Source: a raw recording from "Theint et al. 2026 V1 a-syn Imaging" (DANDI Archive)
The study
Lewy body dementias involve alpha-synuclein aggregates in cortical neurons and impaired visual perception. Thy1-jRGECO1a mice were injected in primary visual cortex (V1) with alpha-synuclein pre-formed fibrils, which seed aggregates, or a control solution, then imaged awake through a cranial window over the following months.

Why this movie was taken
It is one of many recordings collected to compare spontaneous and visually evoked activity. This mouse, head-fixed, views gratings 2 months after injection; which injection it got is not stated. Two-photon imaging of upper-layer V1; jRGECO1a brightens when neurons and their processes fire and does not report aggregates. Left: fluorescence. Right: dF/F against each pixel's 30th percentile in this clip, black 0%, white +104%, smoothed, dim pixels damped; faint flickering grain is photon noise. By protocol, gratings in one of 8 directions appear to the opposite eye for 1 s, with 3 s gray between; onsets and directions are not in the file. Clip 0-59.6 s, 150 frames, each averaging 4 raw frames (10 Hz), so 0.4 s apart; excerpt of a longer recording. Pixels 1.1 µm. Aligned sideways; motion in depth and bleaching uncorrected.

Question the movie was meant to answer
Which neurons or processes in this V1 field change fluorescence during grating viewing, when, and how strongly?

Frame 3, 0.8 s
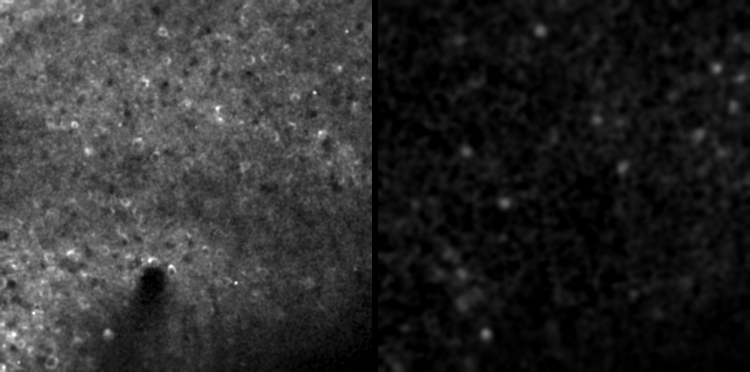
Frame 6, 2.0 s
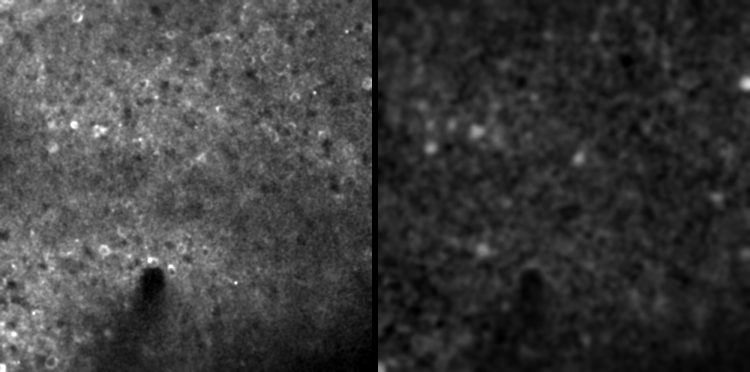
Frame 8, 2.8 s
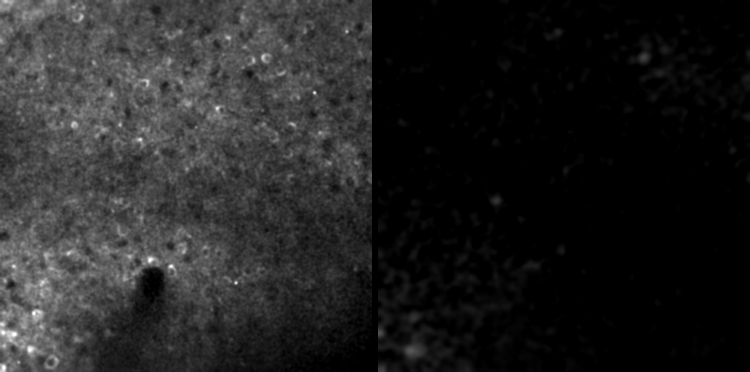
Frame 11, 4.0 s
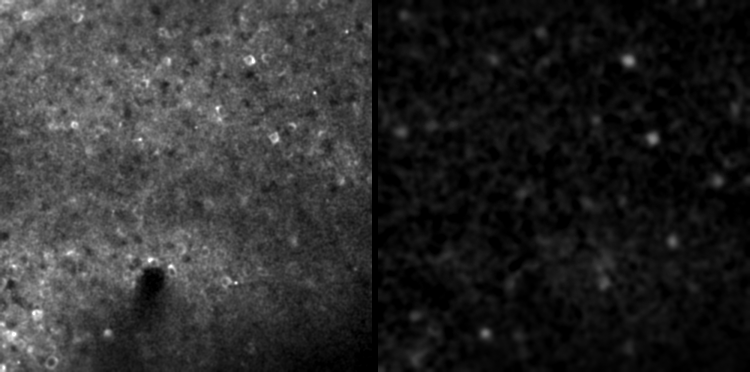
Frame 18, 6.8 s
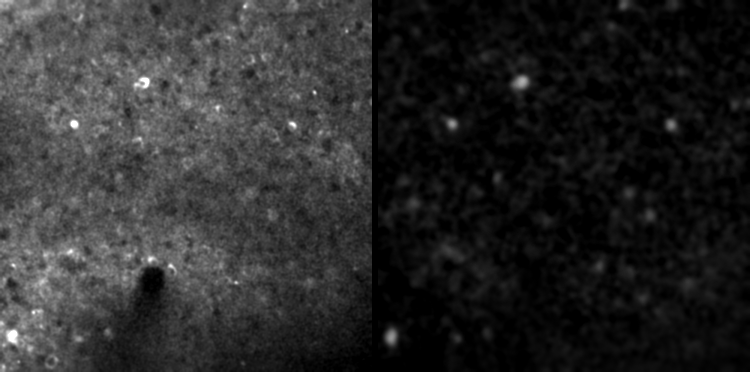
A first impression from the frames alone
Two distant neurons are active together mainly in the gaps between shared activations, as if they prefer gray or are suppressed by gratings. Seen: on the contact sheets both somata are raised at 4.0, 4.8, 28.8, 32.0, 38.8 (weakly) and 55.6 s, none of them neuropil peaks. The shadow cell also fires around 0.8 and 51.6 s. It reaches about +68% at 4.8 s, then fades over 5.2-5.6 s as neuropil rises. Both cells weaken at 56.0 s as most recruits brighten. The upper-right cell is also raised at 27.2 and 47.6 s. Exceptions: it joins the 11.6 s activation, and an upper-field soma that is probably this cell peaks on the 53.2 s beat. Known: mouse V1 contains neurons suppressed by contrast and neurons that follow arousal. Inference: these cells may signal gray, release from suppression or behavioural state, which a search limited to grating-evoked rises would miss. The notes treated them as unrelated spontaneous cells.

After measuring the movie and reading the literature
Two V1 neurons fire between grating-locked population waves
While a mouse watched gratings about every four seconds, two nerve cells roughly 0.3 mm apart in its visual cortex tended to become active about a second before the rest of the field and then go quiet, as cells that prefer the gray pause or are silenced by gratings would, but the file does not say when the gratings appeared, so ordinary grating responses are not excluded.

The test this claim most needs, alignment to real grating onsets, cannot be run: the file holds none, nor running or pupil data. What follows concerns timing relative to the population, not to a known stimulus.

Two V1 somata were reported to fire together in the gaps between shared activations. All 6 listed joint times are real. Yet neither cell opposes the field at zero lag (raw r 0.10 and 0.24), and of 20 joint frames only 4 fall in the lowest third of global signal. 'In the gaps' is better stated as 'earlier in the cycle'.

The field fluctuates with a 3.95-4.0 s period, as the protocol predicts. Both cells lead it by about 1.1 s, and by 0.96 and 1.09 s in raw traces, falling to baseline just after the population peak. With windows chosen on one half of the cycles and tested on the other, the upper-right cell holds in 15 of 15 cycles (14 raw), the shadow cell in 11 (10 raw; raw locking p 0.015), so the second is only moderate. Soma-free control spots show no such lead raw or at the subtraction used, though 5 of 171 do at full subtraction.

A wider early group is less secure: 14 of 171 ROIs with subtraction, but only 3 of 171 without it. Eight early cells chosen in the first half held in the second; the shadow cell missed that cut. Other grating mice support such cells in 1 of 3 at best.

In the same field on black, locking falls to chance and both cells are much quieter, although most highly active cells are too (16 of 20). If the population peak marks the grating, the cells are gray-active and grating-suppressed. But quietness on black, a second onset cluster near phase 0 and early global peaks also fit ordinary ON cells with a later OFF-dominated population peak. I put these at about 50% and 35%.

The pair's co-fluctuation exceeds shared phase (p 0.0008), but it was chosen by eye, and 2.3% of distant pairs match it, 39% in raw traces.

Processing: averaging limits phase to 0.4 s, subtraction enlarges the lead, and the 60-s excerpt gives 15 cycles; none explains the upper-right cell. Suppressed-by-contrast cells in V1 are known (PMC7591255, opened), as are stimulus-inhibited ramp-up cells elsewhere (PMC13496207, opened). The source paper could not be read. Cause, cell type and any link to alpha-synuclein are untested.

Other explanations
1. S and U are ordinary grating-ON cells and the later population peak is partly an OFF or late response; about 35%. For: 1-s gratings would separate ON and OFF by about 1 s; a smaller field-wide onset cluster sits at phase 0 s (63 against 105 onsets); several global peaks fall at phase 3.2-0.4 s (7.2, 12.4, 15.6, 20.4, 40.0, 48.0, 56.0 s); mouse 969 has two groups about 1.5 s apart; both cells are quiet on black. Against: U begins to rise 1.6-2.0 s before the main onset, and S is spread widely.
2. Anticipation of the next grating; about 5%. Not separable from release at a fixed interval.
3. Shared arousal or running as main cause; about 6%. Could add to co-fluctuation but not give 4-s locking. No running or pupil data. On black the 14-ROI early group is mutually uncorrelated (0.012; on-phase group 0.154).
4. Chance; about 3% for the phase (mostly through S, raw p 0.015); a real risk for 'special pair'.
5. Processing artefact; about 1% for the two cells. Subtraction enlarges the lead and creates most of the group above threshold (16 against 3), yet the two cells lead in raw traces and soma-free ROIs do not. Lateral motion, focus and vessel shading do not account for U.
6. Alpha-synuclein effect: untestable, injection not stated.

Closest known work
Nearest: PMC7591255 (Millman 2020, eLife; opened). Two-photon imaging of mouse V1 with 8 drifting-grating directions and gray blanks; counts cells suppressed by contrast in each Cre line, names VIP cells as a major V1 source, and says 1-5% suppressed cells have long been reported. Same: mouse V1, upper layers, gratings and gray. Differs: known onsets, many trials, 2-s gratings with 1-s gray, GCaMP6f, several contrasts.
PMC13496207 (Sci Adv 2026; opened): stimulus-inhibited ramp-up L2/3 cells that rise before a repeating stimulus, explained by relaxation and not prediction. Similar time course; differs in area (PM, PPC), 0.2-s audiovisual static gratings.
PMC10849505 (opened): V1 L2/3, temporally specific activity in gray periods of grating sequences; trained mice.
PMC5519560 (not opened, abstract): grating-driven neuropil in V1; background.
Left as new: only the excess co-fluctuation of this pair in one 60-s clip, which is not secure.

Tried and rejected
- Anticorrelation with global at zero lag: not there.
- Neuropil subtraction as sole cause: rejected for S and U; NOT rejected for the wider group (3 of 171 raw).
- Focus: image-correlation proxy uncorrelated with both cells; it may miss small depth shifts.
- Monitor light leak as clock: dark pixels are 45-64% clipped and follow tissue signal.
- Onset detection in S and U: only 4 and 9 onsets pass, too few to tell a brief ON response from sustained gray activity.
- Pair coupling on black: not significant.
- Neighbouring soma R as control: no 4-s locking (p 0.38-0.54).
- Black-screen quieting as group property: 8 of 14 early ROIs quieter, 3 equal, 3 louder, so not supported.
- Correction to my first draft: of the 8 early cells chosen in half 1, U is one; S missed the cut (0.63 s).

